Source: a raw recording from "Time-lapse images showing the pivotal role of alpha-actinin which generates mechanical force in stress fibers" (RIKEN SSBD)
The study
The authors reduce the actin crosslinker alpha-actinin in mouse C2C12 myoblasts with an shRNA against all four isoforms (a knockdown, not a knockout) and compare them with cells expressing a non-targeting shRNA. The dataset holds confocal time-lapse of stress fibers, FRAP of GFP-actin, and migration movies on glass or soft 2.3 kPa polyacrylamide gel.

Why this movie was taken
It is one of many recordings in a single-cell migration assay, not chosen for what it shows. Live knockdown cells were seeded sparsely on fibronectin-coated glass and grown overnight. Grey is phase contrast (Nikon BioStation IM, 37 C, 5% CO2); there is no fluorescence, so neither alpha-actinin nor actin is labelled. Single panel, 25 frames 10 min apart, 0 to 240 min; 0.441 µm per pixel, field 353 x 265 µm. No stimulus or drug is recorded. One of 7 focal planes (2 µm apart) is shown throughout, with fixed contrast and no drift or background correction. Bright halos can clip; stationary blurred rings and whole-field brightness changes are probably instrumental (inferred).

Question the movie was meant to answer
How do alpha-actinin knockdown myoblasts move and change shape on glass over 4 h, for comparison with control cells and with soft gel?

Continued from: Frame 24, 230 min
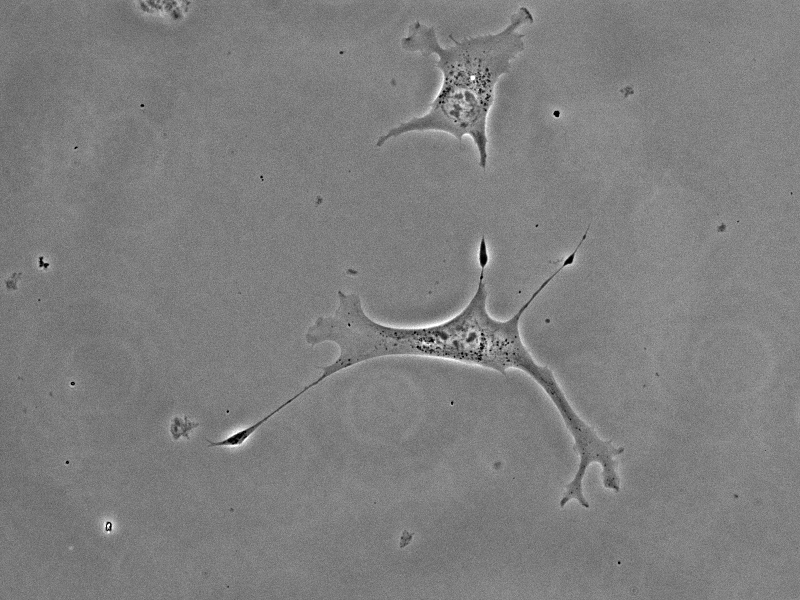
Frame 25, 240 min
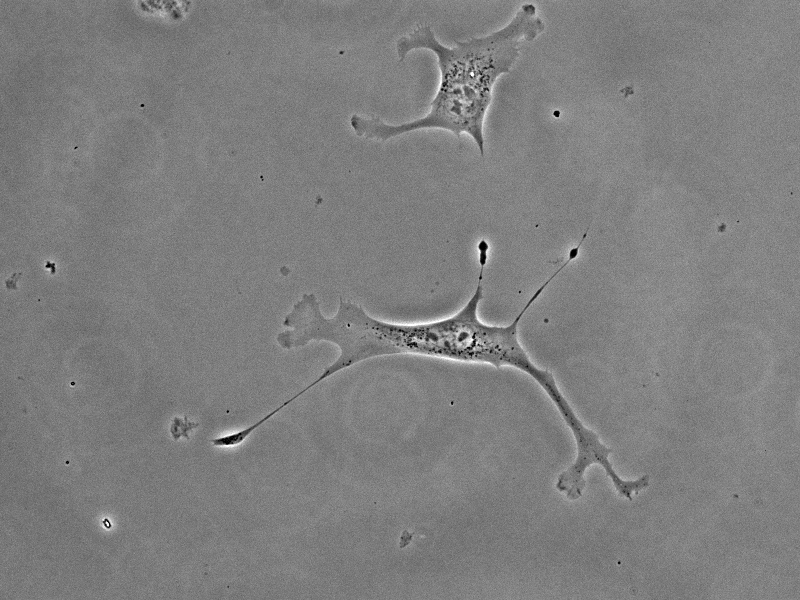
The separated daughters keep protruding, but only the lower one gains ground as a body. Its flank lamella advances another 13 µm or so as a lobed, ruffle-tipped sheet, and the nucleus follows about 4 µm. This strengthens the case for a leading front over the last three frames. The lower arm still competes: one prong extends roughly 15 µm, while the other reopens as a fan.

The upper daughter finally draws in its rear spike by about 6 µm, consistent with weakening anchorage. Its nucleus barely moves, however, so rear grip alone does not explain the stall suggested at 230 min. The side arm extends about 14 µm and opens into a ruffled lamella, probably adding to a tug-of-war among anchored arms.

The tail remnant shortens by about 3 µm and rounds into two joined lobes, as untethered membrane would under surface tension. The small dot stays on the sister's tip, so abscission there remains unresolved.

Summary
A myoblast on fibronectin-coated glass couples actin-driven protrusion to adhesion and contraction, and loosens that balance to divide. From 0 to 90 min this knockdown cell swaps fans and spikes among several arms around an anchored tail, while its nucleus gains little ground. By 120 min the nucleus has moved toward the upper arms and its nucleoli have given way to mottled chromatin, probably prophase. The cell then contracts without rounding fully at metaphase. A probable metaphase plate appears at 140 min and a deep furrow at 150 min, and the daughters begin respreading by 160 min.

Each daughter reuses inherited processes, and even drained ends of the tail refill along their old tracks by 170 min. The upper daughter polarises along its arm at 180 min and crawls away, draining its rear into beads by 200 min. That connection appears broken by 230 min, and the upper daughter stalls between competing arms. The lower daughter stays multipolar until a flank lamella begins to lead from about 220 min, still competing with the lower arm. The molecular forces are inferred, not imaged.

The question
The movie answers this partly. This knockdown cell and its daughters change shape continually but travel in bursts. The mother's nucleus shifts only about 20 µm net by 120 min, mostly after 90 min. After division the upper daughter's chromatin or nucleus moves about 60 µm between 160 and 240 min, mostly by 210, and the lower's about 30 µm (0, 120, 160, 200 and 240 min). Protrusion, retraction, polarisation and division all occur despite reduced alpha-actinin. In two control recordings from this dataset, cells also swap fans and spikes, and one draws out a long, thin, anchored tail; their nuclei shift roughly 10 to 35 µm net in 4 h. Several protrusions or an anchored tail are therefore not in themselves signs of the knockdown. Division interrupts this track, so it does not represent ordinary migration. So few cells, with no soft-gel comparison, cannot show whether speed, branching or persistence is altered, and residual protein is unknown.

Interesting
1. Daughters inherit the mother's anchored arms (120, 160, 170, 200 min). In other cells retraction fibers carry a memory of interphase shape through mitosis and guide respreading [PMC7614879]. A second knockdown recording shows a more fully rounded cell whose daughters also crawl along inherited arms; neither control recording contains a division. I am confident of the reuse, but not of a knockdown effect. Test by measuring mitotic roundness and mother-daughter arm alignment in control, knockdown and rescued cells, and by laser-cutting arms at metaphase.

2. The upper daughter's tail apparently breaks away from the small dot, leaving a remnant on its sister (200, 240 min). Separation may therefore bypass midbody abscission and transfer cytoplasm; migration can rupture the bridge in re-adhering human fibroblasts [PMC5823655]. I am fairly confident of the break; the dot's identity is uncertain. Test with MKLP1 and ESCRT-III (CHMP4B) reporters, a membrane dye and faster imaging.

3. Processes bead, and some refill (beading from 10 min, most clearly 140 to 240 min). This suggests pearling when membrane tension outweighs weakened cortical support. I am confident of the beading and moderately of the mechanism; swellings on thin processes also occur in control cells, so a link to alpha-actinin is speculative. Test with a membrane-tension probe, live actin and microtubule imaging, and shRNA-resistant rescue.

